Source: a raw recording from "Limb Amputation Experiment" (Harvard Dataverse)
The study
The authors implant a window in the dorsal thorax of adult flies so that the ventral nerve cord can be imaged repeatedly over days. Here ten adult females were followed about daily: five intact controls and five with the left front leg cut off at the thorax-coxa joint.

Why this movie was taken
It is one amputated fly of the five. Genotype Act88F-Rpr/+; iav-Gal4/UAS-GFP. White is GFP in axons of chordotonal (proprioceptive) sensory neurons in the front-leg (T1) region; it reports structure, not activity. Two-photon stacks were taken under CO2. There are 15 frames, one per day from day 1 to day 15 after implantation, at about 0 to 14.0 days from the first. The leg was removed after frame 1, on day 2 just before that day's stack (exact time unknown). Inferred orientation: anterior up, fly's left on image left. Field 272 x 181 µm, 0.472 µm/pixel. Each frame is a standard-deviation projection of 101 planes 1 µm apart, so depth is lost; frames are aligned, with fixed contrast and no bleach correction. Black margins are outside the field. Daily remounting, optical clarity and photobleaching can alter brightness or apparent shape, even on one side, in either group.

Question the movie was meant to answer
What, if anything, happens to the labelled axons on each side over two weeks after one front leg is removed?

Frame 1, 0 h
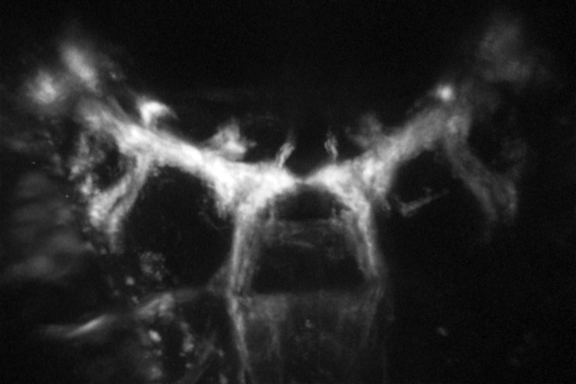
The front-leg chordotonal neurons are stretch and vibration sensors whose cell bodies sit in the periphery, most of them in the femur. Their axons run up the leg nerve into the ventral nerve cord, where claw, hook and club types are known to report joint position, movement and vibration to the circuits controlling posture and walking. Act88F-Rpr kills the indirect flight muscles, clearing the optical path through the dorsal thorax.

Before surgery, both projections are present and continuous: on each side a thick trunk runs from the lateral nerve-entry region toward the midline, gives off a lateral branch that turns posteriorly, and feeds a longitudinal bundle. The two sides nearly meet at the midline. The left arbor is already brighter than the right, so later left-right differences must be judged against this unequal baseline.

Cutting the left leg at the thorax-coxa joint will separate its sensory axons from their cell bodies. In other fly axons, such severing triggers dSarm-dependent Wallerian degeneration, with fragmentation and glial clearance, usually within days. The right front-leg axons keep their cell bodies and serve as an internal comparison. iav-Gal4 also labels chordotonal neurons elsewhere, so some left-side fibres, perhaps including those in the longitudinal bundles, could come from other organs and survive.

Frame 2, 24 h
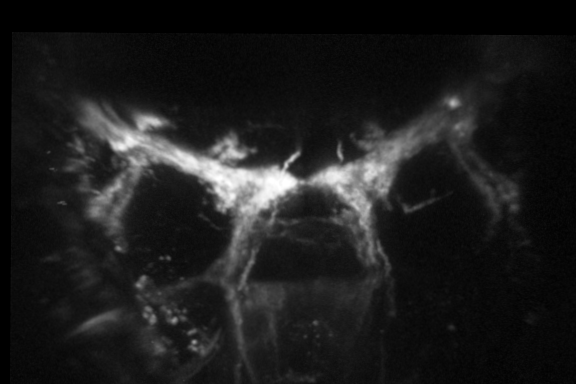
The left front-leg axons have just lost their cell bodies, but their central projections still look structurally intact. The left trunk runs unbroken from the nerve-entry region to the midline, its parallel fascicles still smooth, and the lateral branch and longitudinal bundle remain attached. This fits the stack's timing, just after the cut: in other fly axons, severed segments pass through a latent phase of hours before dSarm-driven breakdown. During that time the stump probably lives on its remaining NMNAT and NAD+, and GFP already in the axon keeps it visible, so brightness says nothing about whether it still works.

The left lateral branch is dimmer, and the hazy signal at its nerve entry has gone. The matching haze on the intact right side has also faded, so a change in imaging depth or clarity after remounting is the likelier cause, although a direct effect of cutting the nerve can't be excluded on the left. This frame is best treated as a second, near-baseline view.

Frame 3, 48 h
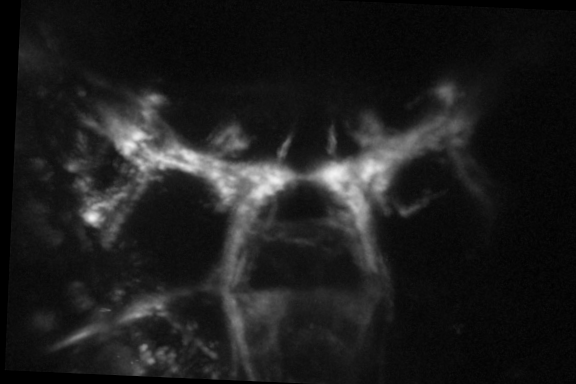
About a day after losing their cell bodies, the left front-leg axons are probably starting to break down. Their trunk still reaches the midline, but its smooth parallel fascicles have become patchy, with bright clumps near the nerve entry and dimmer stretches between. The medial arbor loses about a third of its brightness while the right one does not dim, so its lead is gone. The left tuft just anterior to the trunk also loses most of its lead. A thin side process off the left medial arbor, continuous at 24 h, is reduced to faint traces, while the one off the right arbor persists. This would fit early Wallerian degeneration, in which, in other fly axons, dSarm activation depletes NAD+ and the axon fragments before glia clear it. Severed front-leg taste axons were already gone from the nerve cord by 48 h (PMC5565368).

The evidence is still provisional: fine fibres are blurrier on both sides, and the intact right lateral branch fades while the left one does not, so part of the change is probably optical. The left longitudinal bundle persists, perhaps carried partly by axons from uncut organs. The oblique posterior-left process, now more visible, probably came into better view, since overnight growth on that scale is unlikely.

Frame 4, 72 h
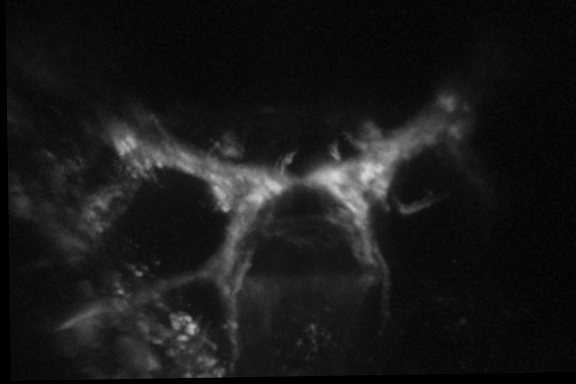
Three days in, and about two days after the cut, the left front-leg axons are probably degenerating unevenly, with some terminals failing before the trunk. The left tuft anterior to the trunk loses about two-thirds of its brightness in a day and shrinks to a small remnant, while the right tuft dims far less; the left, brighter at 48 h, now has roughly 60% of the right's signal. In two intact flies of the same study the left tuft stays visible for two weeks, so this is the clearest sign so far of real loss.

The trunk has dimmed and looks granular rather than fascicled. The lateral branch has lost its bright clump and is faint where it meets the trunk. Yet the trunk still reaches the midline without a clear gap, so either breakdown is still partial or fragments that keep their GFP await glial clearance. The left medial arbor is now about a fifth dimmer than the right.

The intact right lateral branch nearly disappears, so much of the overall loss, including some in the left branch, could be optical or bleaching. The left longitudinal bundle and the oblique process joining it persist, as expected if uncut organs, perhaps in the wing or another leg, supply some of these axons. The bright granules posterior-left lie away from the severed trunk and are more likely other tissue than axon debris.

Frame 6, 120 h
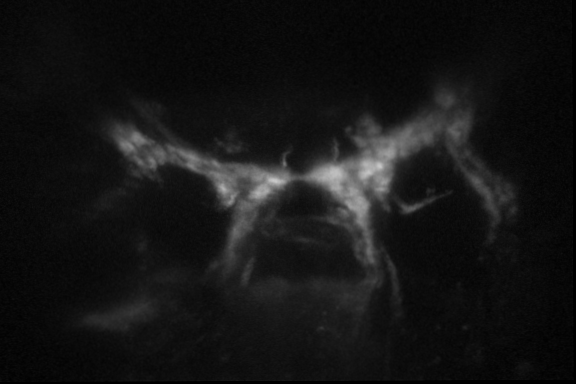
About four days after losing their cell bodies, the left front-leg axons are fading selectively. The left tuft anterior to the trunk shrinks to a faint remnant with about a quarter of the right tuft's signal, while the right tuft stays bright. That side difference is hard to explain by clarity, because the left trunk beside it is still well seen. The trunk runs unbroken to the midline, slimmer in its middle stretch and now dimmer than the right. Distinct streaks are visible in it again, so the granular look at 72 h was weaker evidence of fragmentation than I suggested. In other flies, severed front-leg taste axons were gone from the nerve cord by 48 h (PMC5565368); here clearance may be slower in the trunk, or some trunk fibres may come from uncut organs.

The right lateral branch steadily returns over these two days. Regrowth in an uninjured nerve is unlikely, so its earlier disappearance was probably optical. The left lateral branch does not recover and is now barely visible. Intact flies of the same study keep this left branch, which favours real loss, though poor clarity could mimic it: the left oblique process and posterior longitudinal bundle blur or vanish too, along with the neighbouring granules. That shared fading argues against assigning the posterior loss to axon degeneration alone.

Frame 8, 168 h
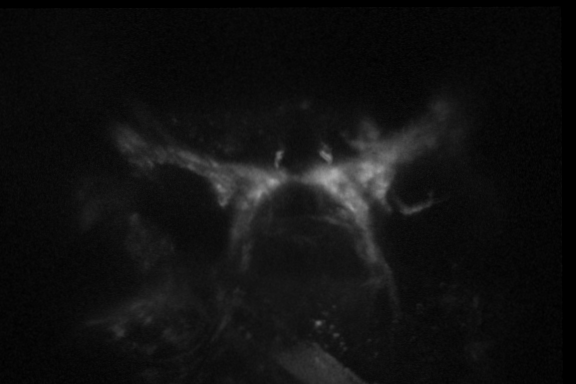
About six days after the cut, the left front-leg projection has dimmed further, but its trunk is neither cleared nor visibly broken. It still runs from the nerve entry to the midline, with streaks along it and the medial arbor attached. The left tuft anterior to the trunk is now almost lost in the background, while the right tuft remains. Fragmented axons awaiting slow glial clearance, or surviving axons from uncut organs sharing this path, could each leave the trunk remnant; GFP cannot separate them.

The biggest loss is on the intact side, where the right lateral branch fades and then disappears, and the lateral trunk dims with it. These axons still have their cell bodies, so poorer optical access is likelier than degeneration. The left lateral branch is different: it was already nearly gone when the right one was clear, and it stays visible in intact flies of the same study. Real loss therefore remains the likelier reading there, although this frame alone cannot show it.

Thin paired processes near the midline, just anterior to the arbors, change shape on both sides, which argues against an injury effect. The granules and broad band newly visible posteriorly are probably other tissue shifted into view, not axon debris.

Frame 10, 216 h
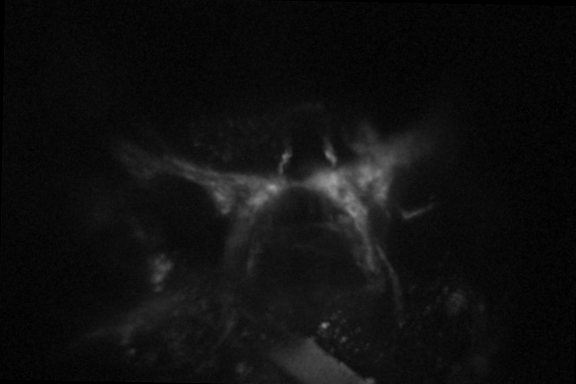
About eight days after the cut, the left front-leg projection still looks incompletely lost, with no clear new step of breakdown. Its trunk remains continuous to the midline, and fine parallel streaks still run along its slimmer middle stretch. In fly olfactory axons, severed segments are mostly fragmented and cleared by about this age, so these streaks make surviving axons from uncut organs somewhat more likely, although uncleared remnants remain possible.

Both sides brighten around 192 h, then dim by 216 h, with the lateral trunks fading on the left and the right alike. The two longitudinal bundles lose a similar fraction of their signal. Severed axons can't receive new GFP from their lost cell bodies, so this shared rise and fall is probably optical.

The right medial arbor remains nearly twice as bright as the left, reversing the baseline order, and this ratio barely changes while both sides rise and fall. The left tuft stays a faint remnant and the left lateral branch stays absent. These differences are still indirect, but they survive the shared optical swings and are the best signs of left-sided loss.

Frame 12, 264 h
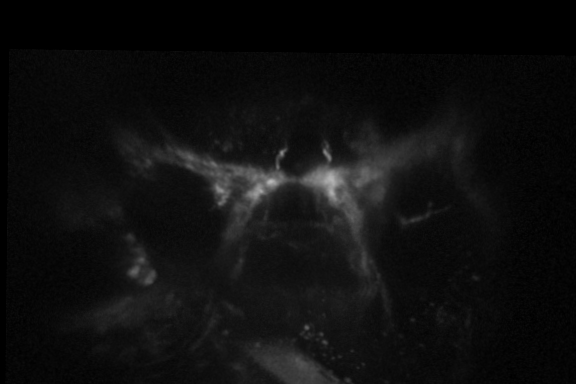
About ten days after the cut, the left front-leg projection shows no further loss. Its trunk still reaches the midline as fine streaks, and a short lobe on the posterior side of the left medial arbor, mirrored by a similar lobe on the right, stands out as a sharp granular cluster. Those grains could be uncleared debris or ordinary varicosities. In young flies no tracts of severed olfactory axons were detectable ten days after injury (PMC5034330), so continuous streaks this late make surviving axons from uncut organs, or unusually slow breakdown, more plausible than complete fragmentation.

The larger change is on the intact side. The right arbor brightens at 240 h, then dims and blurs by 264 h while the left grows crisper. The right lateral branch does the opposite: it is out of view at 216 and 240 h, then faintly reappears by 264 h along with the far end of the right trunk. Axons with their cell bodies are unlikely to gain and lose material so fast, so optical access probably differs by side, place and day. The left lateral branch does not reappear with it.

The right medial arbor stays brighter than the left even while blurred, so the reversal of the baseline order holds. The left longitudinal bundle, blurred at 240 h, is partly visible again, arguing against progressive degeneration there.

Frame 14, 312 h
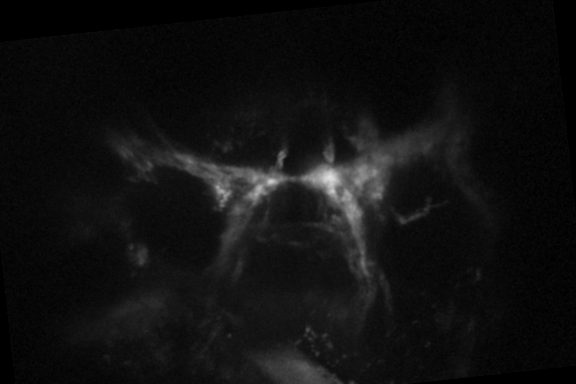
About twelve days after the cut, the left front-leg projection is holding its form. Its trunk still reaches the midline in continuous streaks, and the short granular lobe on the posterior side of the medial arbor stays in the same place. A comparable, partly granular lobe sharpens on the right by 288 h and remains visible, so this texture also occurs in axons that keep their cell bodies. That makes ordinary varicosities likelier than uncleared debris on the left. Such stability so late again favours surviving axons from uncut organs, or unusually slow breakdown, over progressive fragmentation.

The right medial arbor and longitudinal bundle brighten over these two days, widening the right arbor's existing lead over the left. Partial loss of severed left axons could underlie that lead, but its latest widening comes mainly from a gain on the uninjured side, probably optical. The lateral trunks tell a different story: the blurred right one is no brighter than the left, so trunk brightness is a poor measure of injury here. The right lateral branch stays visible on both days while the left one remains absent, and the left tuft is still only a faint remnant. The left bundle still fades out posteriorly sooner than the right, without a clear new loss.

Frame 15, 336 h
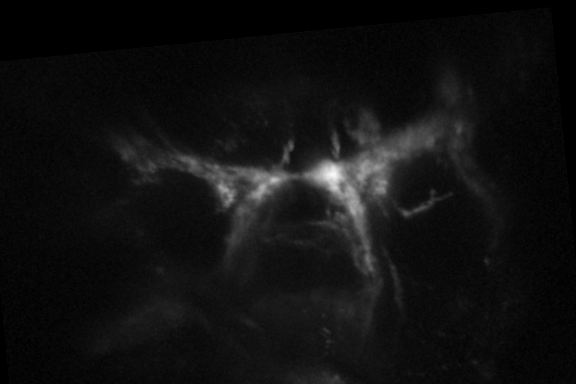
About thirteen days after losing their cell bodies, the left front-leg axons show no new breakdown. Their trunk still runs unbroken to the midline, and the granular lobe of the medial arbor stays in place, slightly blurrier. The left longitudinal bundle fades out a little sooner posteriorly, but nearby tissue dims with it, so this is probably optical.

The right lateral trunk, the tuft anterior to it and the lateral branch descending from its nerve entry become clearer; the trunk and tuft nearly double in brightness. New growth is unlikely in an uninjured adult nerve; better optical access would suffice. The left tuft and lateral branch do not return. This widens the side difference without any matching loss on the left.

Over two weeks, the left projection went from brighter than the right to generally dimmer, most of that shift coming in the first days after the cut. The selective loss of the tuft and lateral branch, which two intact flies of the same study keep on the left throughout, fits degeneration of severed axons, with surviving fibres from uncut organs or uncleared remnants keeping the trunk visible. Left-right ratios across all the amputated and intact flies are the proper test of its size.

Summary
Front-leg chordotonal neurons report joint position, movement and vibration through axons entering the ventral nerve cord; GFP shows their structure, not their function. At 0 h both projections were continuous, the left brighter, a lead also seen in intact flies and so probably due to the preparation. The left leg was cut before the 24 h stack, when its axons still looked intact, as expected in the latent phase before Wallerian degeneration. By 48 h the left trunk was patchy and its medial arbor had lost its lead. By 72 h the left tuft anterior to the trunk had collapsed to a remnant, and by 120 h it held about a quarter of the right tuft's signal. The left lateral branch was barely visible by 120 h and gone by 168 h; neither part clearly returned by 336 h. From 72 h on the left medial arbor stayed dimmer than the right. The left trunk stayed continuous, probably through surviving fibres from uncut organs or uncleared remnants. The right side also faded, and its lateral branch dropped out of view from 168 to 240 h, then returned at 264 h. Since intact axons should not vanish and return, much of the day-to-day fluctuation is probably optical, with bleaching a likely part of the shared dimming.

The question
Largely answered for this fly. After amputation the severed left projection loses its anterior tuft and lateral branch within about four to six days and its medial arbor dims, then little more changes; the right keeps the same parts. The tuft shows this best: over three times brighter on the left at baseline, it is dimmer than the right on every day from 72 h. Two intact flies keep the left tuft and branch for two weeks, and three other amputated flies show the same drop in the left tuft. In one intact fly the whole right side dims and its tuft fades with the trunk beside it, as expected of an optical loss; here the left tuft goes while its trunk stays visible. This supports partial degeneration, but fragmentation and clearance were never resolved, and trunk brightness is too variable to use, the left even matching or exceeding the right from 264 to 312 h. The trunk's persistence remains unexplained.

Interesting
1. The left lateral branch and anterior tuft disappear while the trunk persists, still finely streaked at 264 h. Front-leg axons may supply those parts almost exclusively, while other organs share the trunk. Elsewhere, cut front-leg taste axons were gone by 48 h (PMC5565368), so a trunk lasting two weeks is unlikely to be ordinary debris. Moderate to good confidence, as the loss recurs in other amputated flies. Label front-leg neurons alone, or section the cord after amputation; dSarm loss in the sensory neurons should preserve the lost parts if they degenerate.

2. Fine strands spanning the space between the longitudinal bundles remain partly visible at 336 h, some apparently joining the right bundle. They may be crossing axons from intact organs, leaving some input on the deprived side. Low confidence, because projection loses depth. Single-cell labelling would trace their origin; calcium imaging during right-leg movement would test function.

3. A thin process lateral to the right medial arbor, with a small spur present from 0 h, keeps its form for two weeks. A fainter left counterpart is seen at 0 and 24 h and is gone, apart from faint traces, by 48 to 72 h. It could be a fine front-leg axon branch lost after the cut, but a similar left process survives in another amputated fly, so it may arise from different neurons or be an autofluorescent trachea. Low confidence. Check GFP-negative flies, spectral signal and individual stack planes.

